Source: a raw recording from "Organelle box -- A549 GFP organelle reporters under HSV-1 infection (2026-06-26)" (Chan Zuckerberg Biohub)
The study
Live A549 human lung adenocarcinoma cells, each well carrying one GFP-tagged organelle marker, were left uninfected or given mCherry-tagged herpes simplex virus 1 (HSV-1) at MOI 3 and imaged on a spinning-disk confocal.

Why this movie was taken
It is one of many fields in an organelle-reporter collection, not chosen for what it shows, and may be uneventful. This marker has 32 infected fields (wells B2, C2) and 9 uninfected fields (well A2); fields of one well may overlap and are not independent replicates. This field received virus. Top left: GFP-tagged H2BC21, a chromatin marker (maximum projection, possibly not the cells' whole depth). Top right: label-free phase, one plane. Bottom left: the virus's mCherry, which fills infected cells, one plane. Bottom right: Hoechst (DNA), one plane. Seven frames, at 0, 3, 6, 9, 12, 15 and 18 h after virus was added; 0.352 µm per pixel. Cells can move, divide or detach unseen between frames. Fluorescence has fixed contrast and gamma 0.7, and the brightest parts can saturate. Bleaching, drift and focus are uncorrected.

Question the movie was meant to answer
Over 18 h after virus is added, do the chromatin marker, DNA stain, viral mCherry and cell shape change, and if so when and in which cells?

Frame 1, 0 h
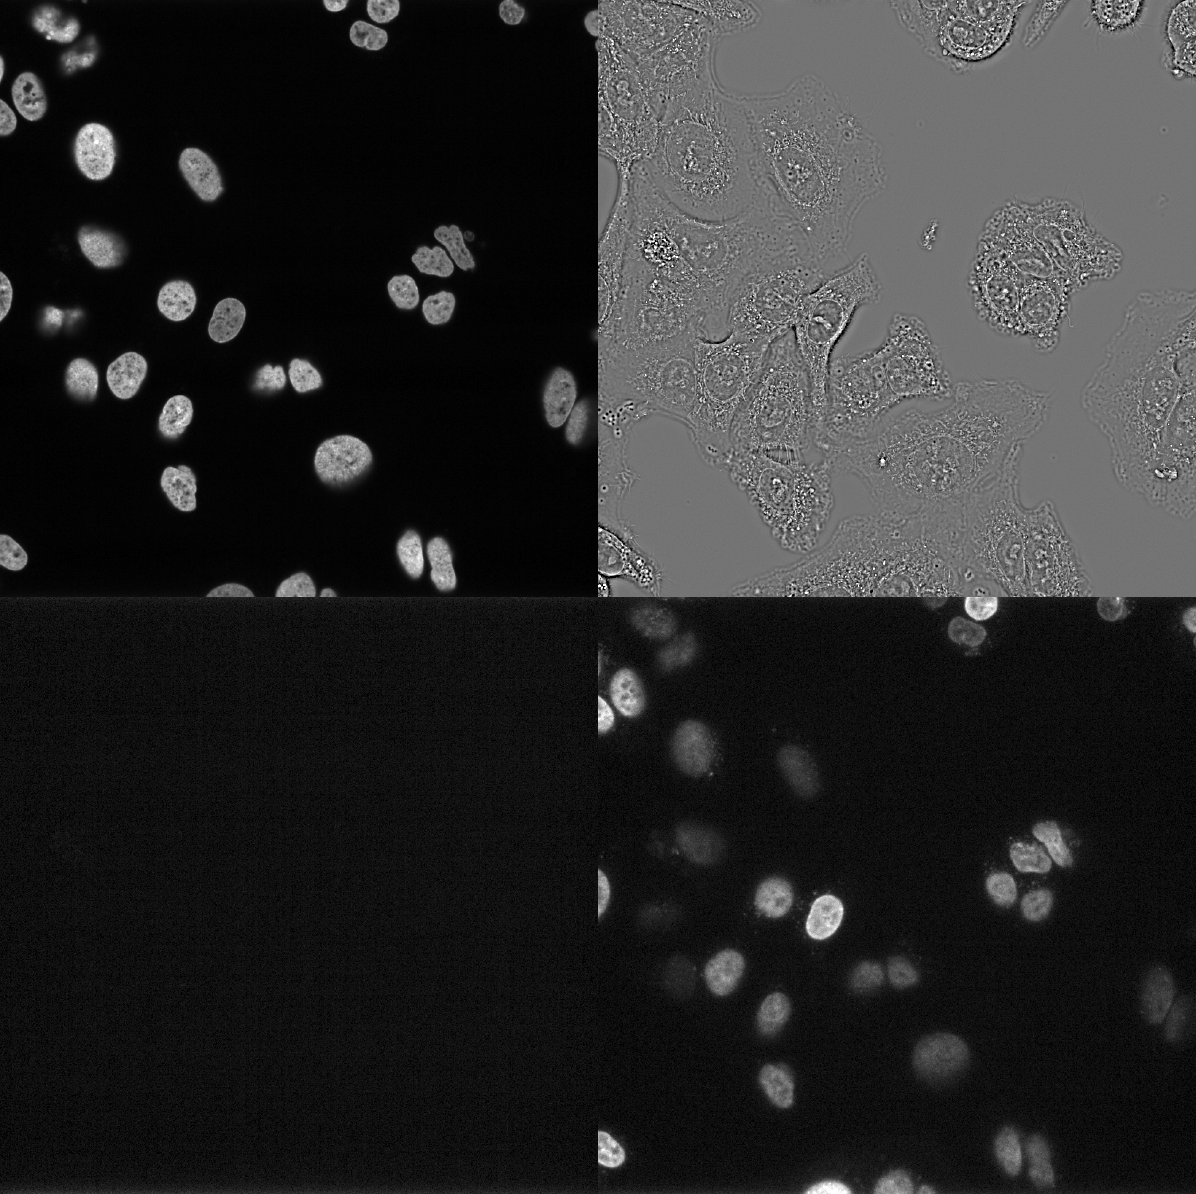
These A549 cells are lung epithelial tumour cells whose H2B-GFP is built into nucleosomes, so the marker reports where chromatin lies, while Hoechst reports DNA directly. Normally, interphase chromatin fills the nucleus except for nucleoli. HSV-1 exploits this compartment: from other work, its capsids travel along microtubules to nuclear pores and inject DNA, which is transcribed by host RNA polymerase II. Viral genomes then replicate in nuclear compartments that can enlarge and push host chromatin toward the nuclear edge. The experiment asks whether that remodelling appears here, and how it relates to mCherry, which reports viral gene expression, and to cell rounding.

At 0 h the cells show no detectable viral expression: mCherry is at background throughout, as expected before incoming genomes could produce enough fluorescent protein. This does not tell us which cells have taken up virus. Most nuclei are oval, with H2B spread through a finely textured interior and dark gaps that are probably nucleoli. A few are lobed or fragmented, a pre-existing abnormality rather than a viral effect. Most cells are flat, spread in islands with thin margins, though a few along one edge are rounder. Hoechst varies more between nuclei than H2B, probably reflecting dye uptake and its single focal plane.

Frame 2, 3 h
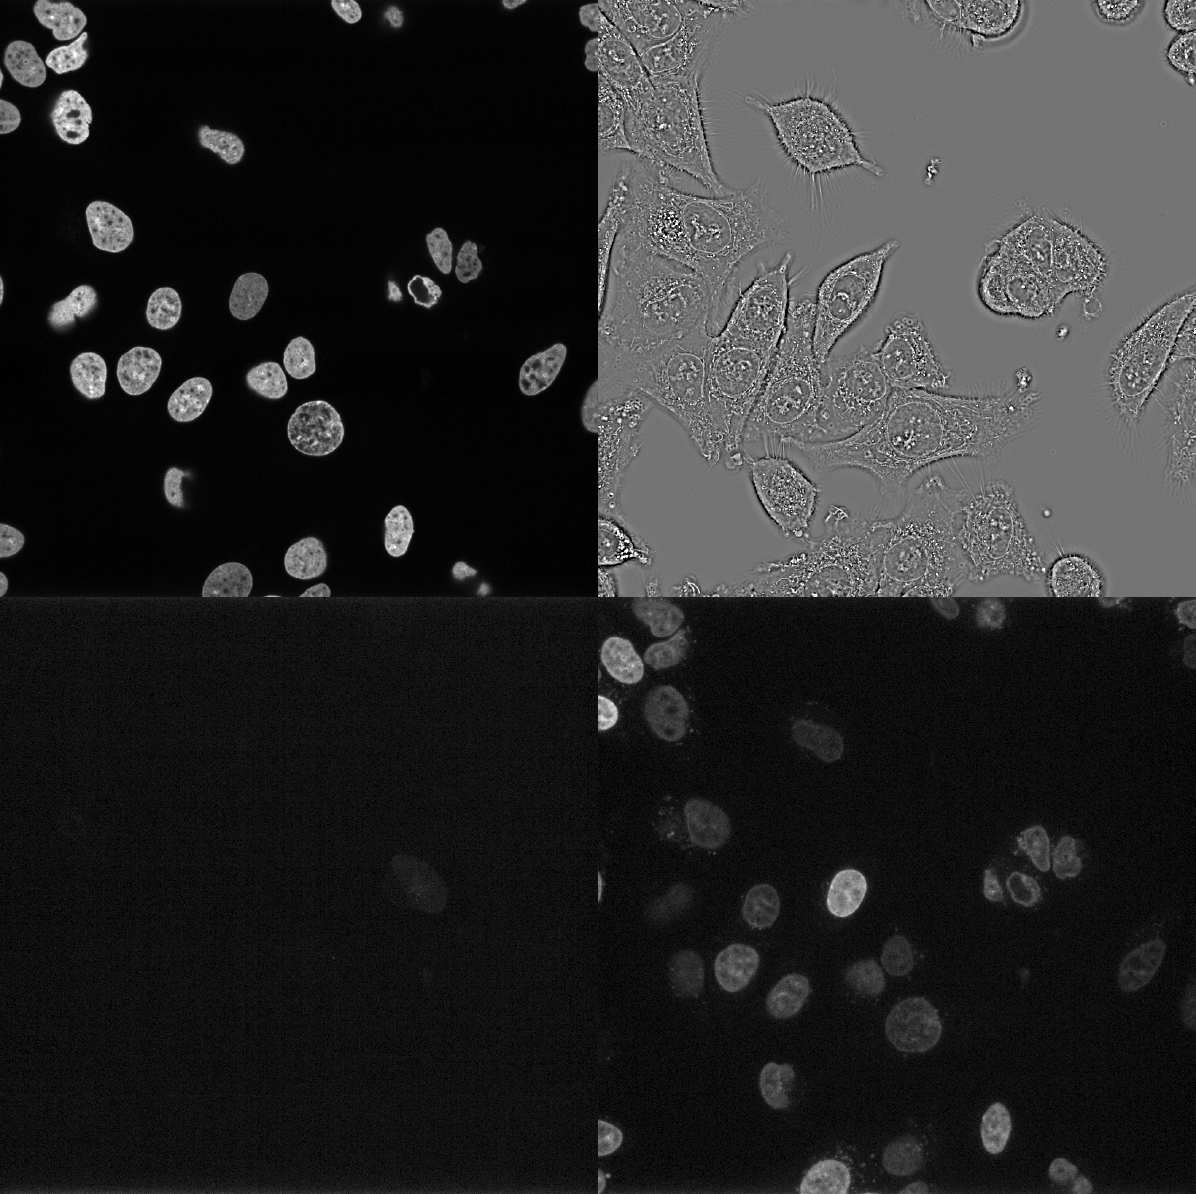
The first detectable viral expression appears in the compact four-nucleus island, where one cell now carries faint mCherry. Its nucleus has lost interior H2B and Hoechst signal and keeps a thin, irregular shell of chromatin around a dark core. Loss of both markers argues that host chromatin itself has moved outward, probably displaced by a growing viral compartment, though 3 h is early for that (in Vero cells, small compartments coalesce at around 4 h; PMC6832731) and a nuclear vacuole or unrelated damage is possible.

The large round nucleus in the central cell has also reorganised, with H2B now in coarse clumps and a bright rim. Without detectable mCherry there, early infection or preparation for mitosis could explain it; sharper focus than at 0 h may exaggerate the texture.

Several mCherry-negative cells have pulled in their broad margins, leaving spindle-shaped bodies with fine spikes, probably retraction fibres still attached to the substrate. Cell cover of the field falls from about 60% to 54%, while uninfected fields imaged the same way gain cover over these 3 h. This weakened spreading is therefore probably a response to virus addition that precedes reporter expression, rather than ordinary motility, though a difference in how the wells were handled cannot be excluded.

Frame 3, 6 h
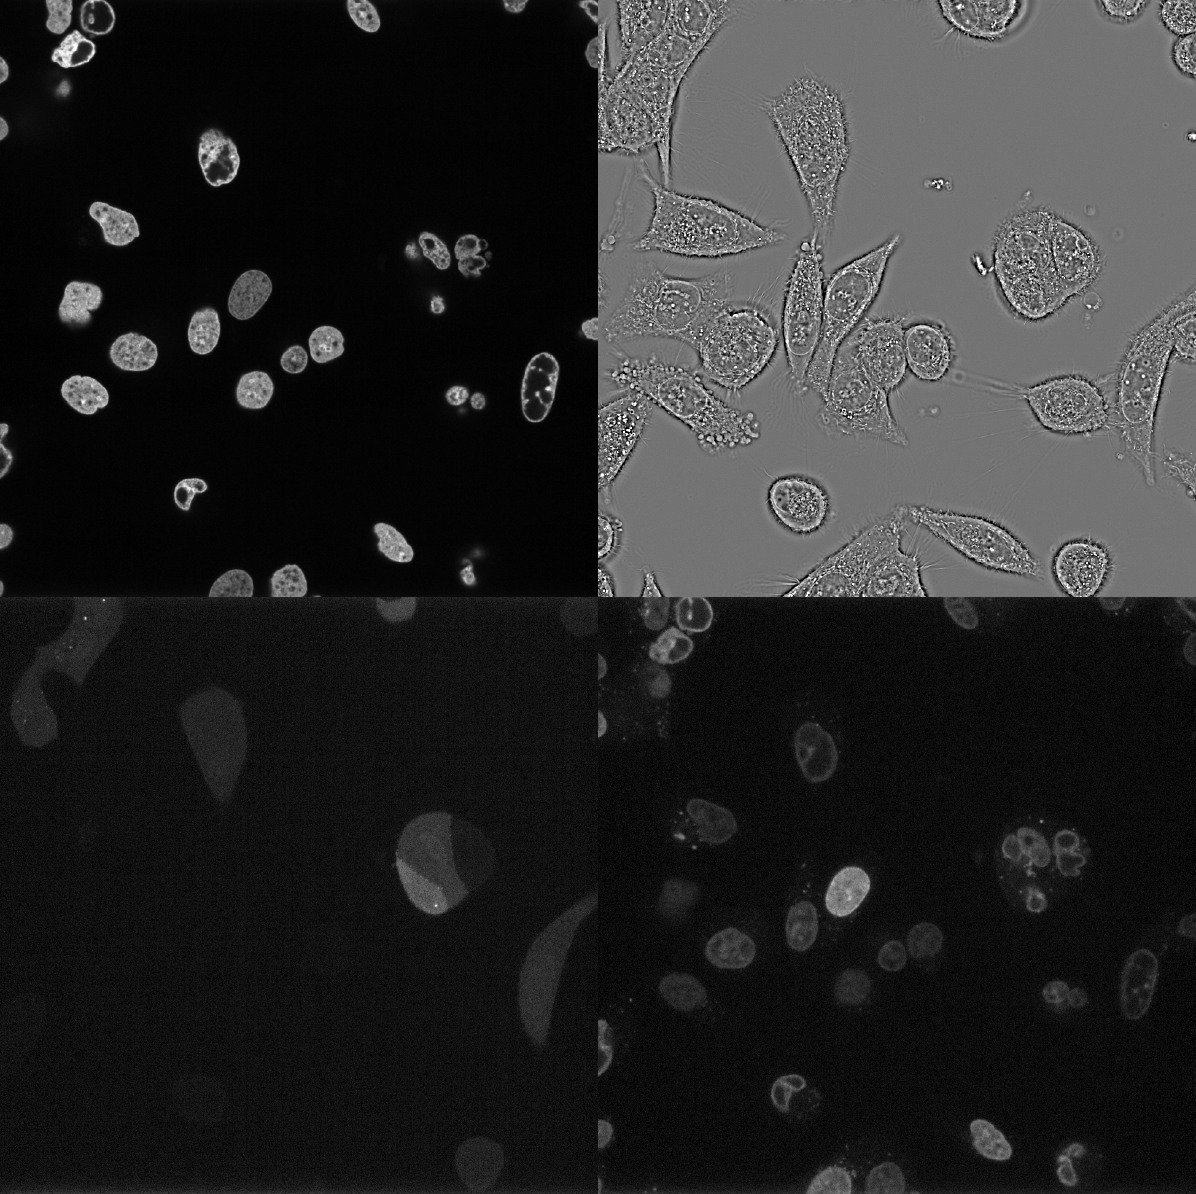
Viral expression and chromatin remodelling are now advancing in the same cells, at different rates. mCherry has appeared in the upper-left group, the upper spindle cell, the right-edge cell and a few rounded cells, while much of the central cluster stays negative with textured, filled nuclei. The right-edge nucleus has lost nearly all interior H2B, leaving a rim with a few clumps; the upper spindle cell's nucleus is only partly hollow. Hoechst shows the same rims, so DNA has moved with its histones, most likely pushed aside by growing viral replication compartments. This pairing across several cells strengthens the viral reading at 3 h.

In the island, mCherry differs sharply between neighbours, so these cells have not fused. The first expressing cell is the brightest and its nucleus, smaller in this view, is still a Hoechst ring around a dark core. The dimmest neighbour's nucleus is already split around dark compartments, so clearing does not wait for strong reporter signal.

The central cell has retracted. The mCherry-negative cell that now lies at its far end is probably the same cell, with two small, separate chromatin bodies in place of one large clumped nucleus. A thin strand runs from it toward a rounded, mCherry-negative neighbour. Division is possible, but the cluster has no more cells than at 3 h and the rounded cell's nucleus resembles one already present then, so nuclear lobulation or a failed division fits as well.

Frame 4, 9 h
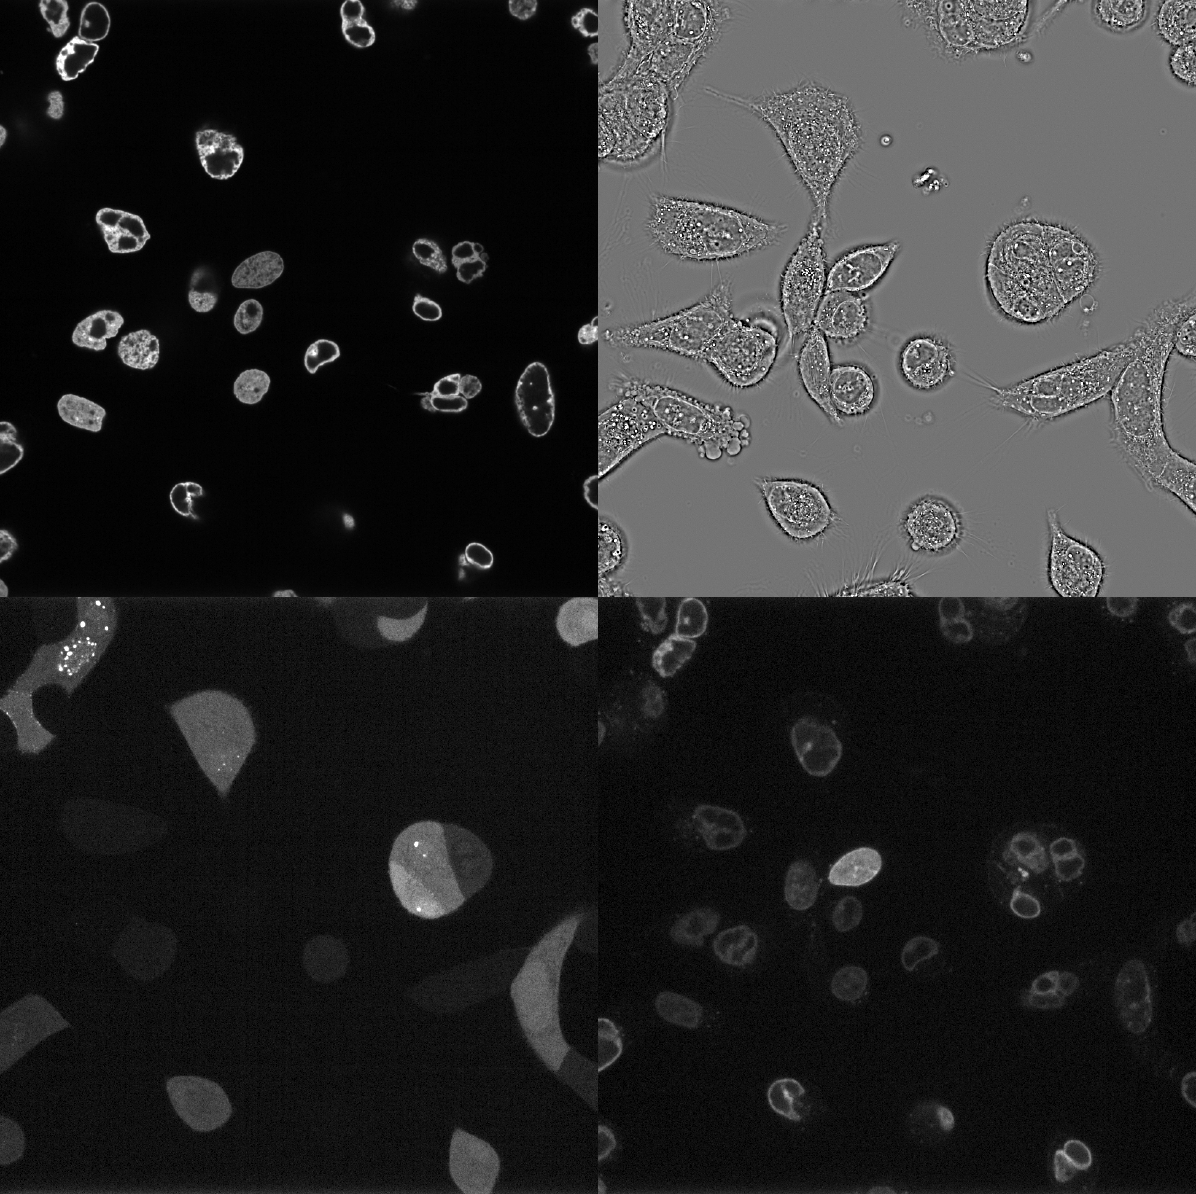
Infection has spread to later cells, and their chromatin clears while mCherry is still faint or barely present. In the left pair, the left cell's nucleus has opened a large void of about 30 µm² in H2B while its mCherry is at most a trace above background, whereas its partner is faintly positive with chromatin only coarsened. Remodelling can therefore precede clear reporter signal. The left spindle cell is also newly faint, its chromatin divided around several dark compartments that may be separate viral replication sites merging. By contrast, the much brighter upper spindle cell remains only partly hollow, so reporter level does not predict nuclear remodelling.

The cell with the split nucleus and the rounded cell near it both switched from filled nuclei to H2B rims around dark cores, and both now show weak mCherry. A fine H2B thread leaves the multilobed nucleus and passes beyond the cell's tip, along the fibres pointing at the rounded cell. It may be a chromatin bridge from an incomplete division, or chromatin drawn out as the cell pulled back; the two nuclei hold unequal H2B, so they are not clearly sisters.

mCherry has accumulated in the earlier expressers, with bright puncta in the upper-left group, perhaps vesicles or protein aggregates. Shape follows infection poorly: the upper spindle cell stays spread, two lower expressers have become tapered again, and an mCherry-negative cell carries enlarged blebs.

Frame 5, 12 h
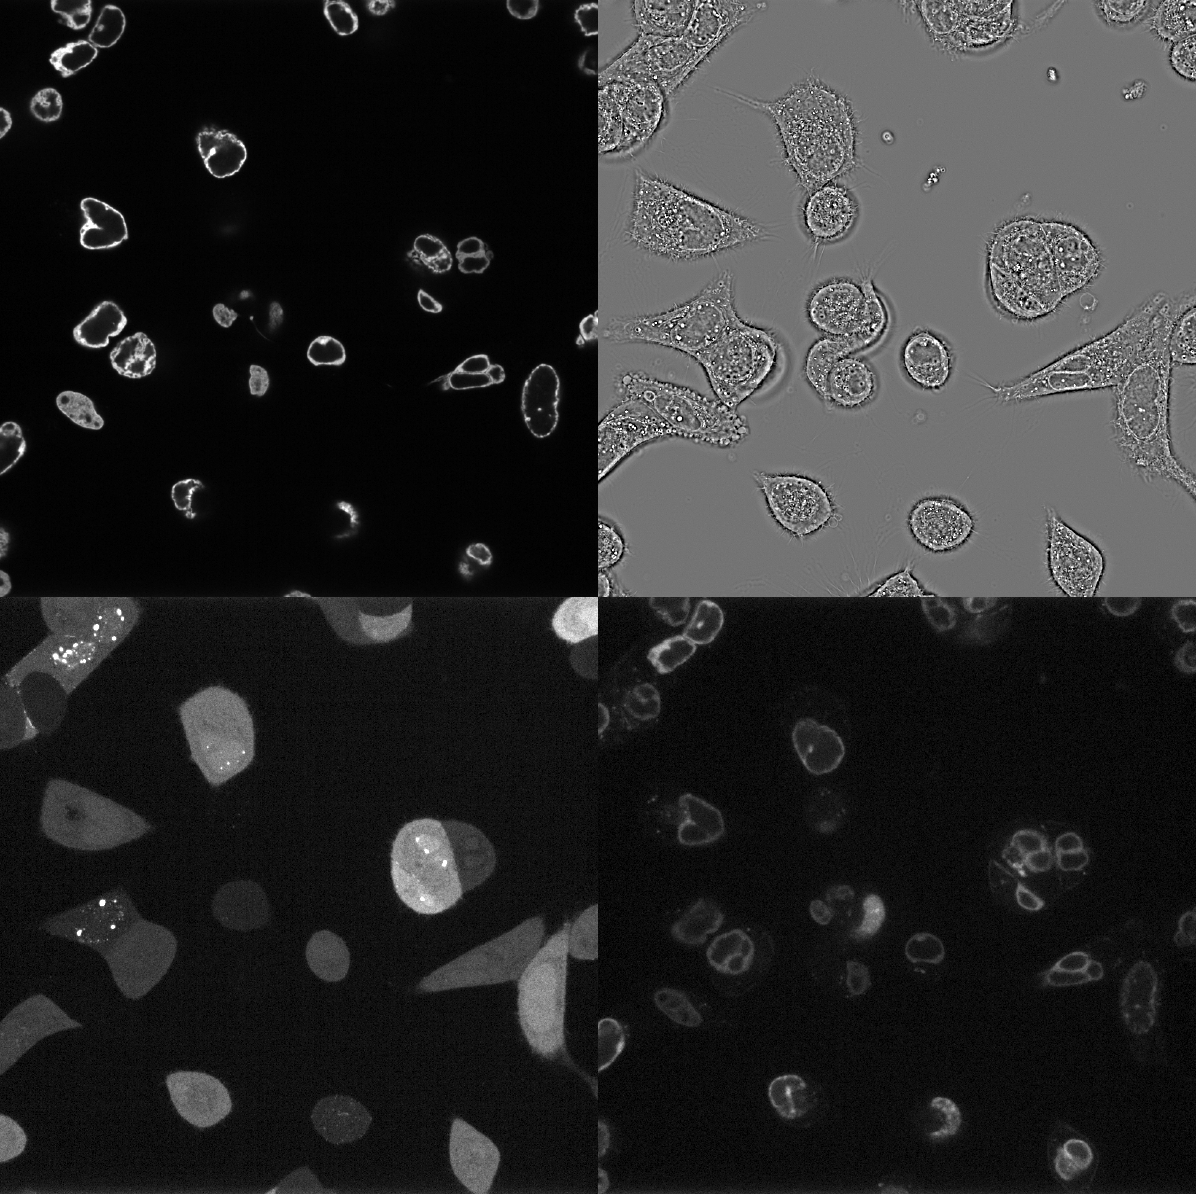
Viral compartments are now enlarging and apparently merging inside nuclei that were only partly cleared. The left spindle cell's several dark spaces have become one large cavity, bounded by a thin, indented rim of H2B and Hoechst, while its nucleus has grown from about 247 to 278 µm² and its mCherry has risen more than tenfold. This supports the merging suggested at 9 h; in other HSV-1-infected cells small compartments likewise coalesce as H2B moves to the edge (PMC6832731). The upper spindle cell, long bright but partly filled, is now almost hollow, so its remodelling was delayed rather than blocked.

Infection also reaches new cells. The left pair now differs: the cell whose chromatin had opened first has a hollow nucleus with bright mCherry puncta in dim cytoplasm, while its neighbour's mCherry is brighter and diffuse. Faint expression appears in a rounded central cell and a lower rounded cell, whose chromatin forms a crescent. The blebbing cell's large blebs have shrunk though small ones persist, and its nucleus, with mCherry still at most a trace, has opened small round dark compartments.

The central cluster has contracted and rearranged, with one thin, mCherry-negative cell curving around its neighbour. It appears to be the cell with the unusually Hoechst-bright, H2B-dim nucleus seen from the start. That nucleus now looks blurred and both signals have fallen, H2B about sixfold, so movement out of the imaged depth is likely and chromatin loss is unproven.

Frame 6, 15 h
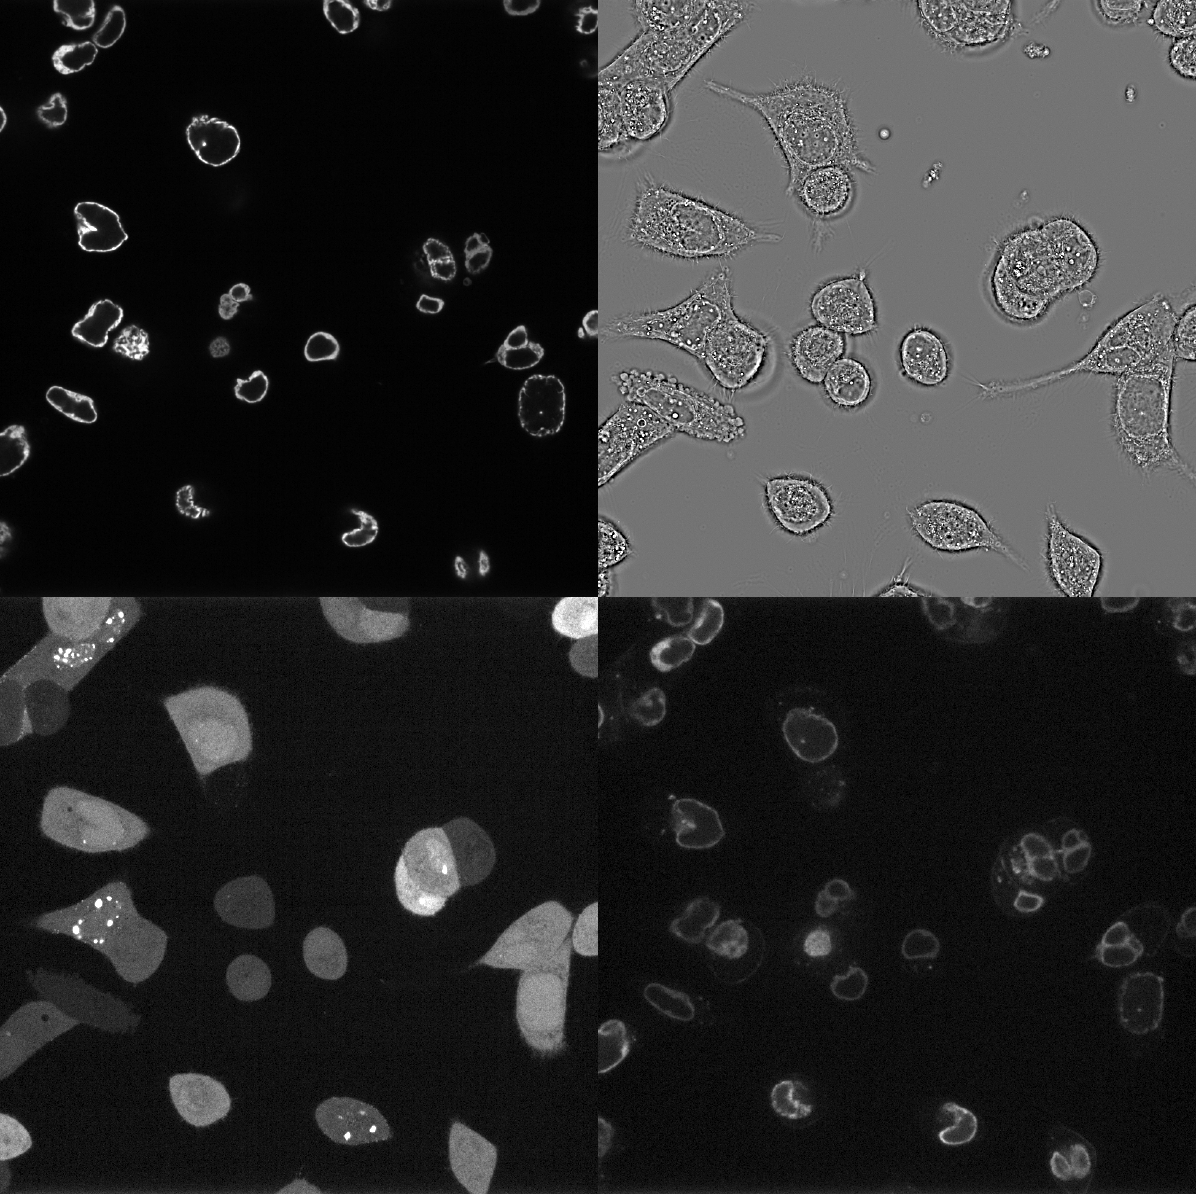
The late-infected cells are now clearing their chromatin. At 12 h the lowest cell of the central cluster still had a filled nucleus and the blebbing cell's nucleus had only small dark compartments; each now has an H2B and Hoechst rim around a dark interior. mCherry is faint in the blebbing cell and almost three times stronger in the cluster cell. In both, most host chromatin was reorganised within one 3 h interval, so the blebbing cell was infected rather than simply dying. The rounded cell beneath the upper spindle cell shows the first trace of mCherry.

In the two spindle cells, mCherry is about 1.2-1.3 times brighter over the hollow nucleus than in the cytoplasm, as it already was in the right-edge cell. Space freed of chromatin may admit more reporter, though greater cell thickness there could contribute.

Clearing is not uniform: the nucleus of the left pair's right-hand cell has lost its rim-and-void pattern and looks compact and clumped in both H2B and Hoechst. It may be collapsing, or the cell may have risen so that only the clumped cap of its nucleus is sampled. The lower rounded cell gained bright puncta and extended a tail, so expression does not force rounding.

The thin curved cell has probably become the rounded, mCherry-negative cell, still Hoechst-bright and H2B-dim. Its H2B was relatively low while the cell lay flat, which suggests low reporter expression; the further fall came as it rounded, so depth or nuclear damage must be added.

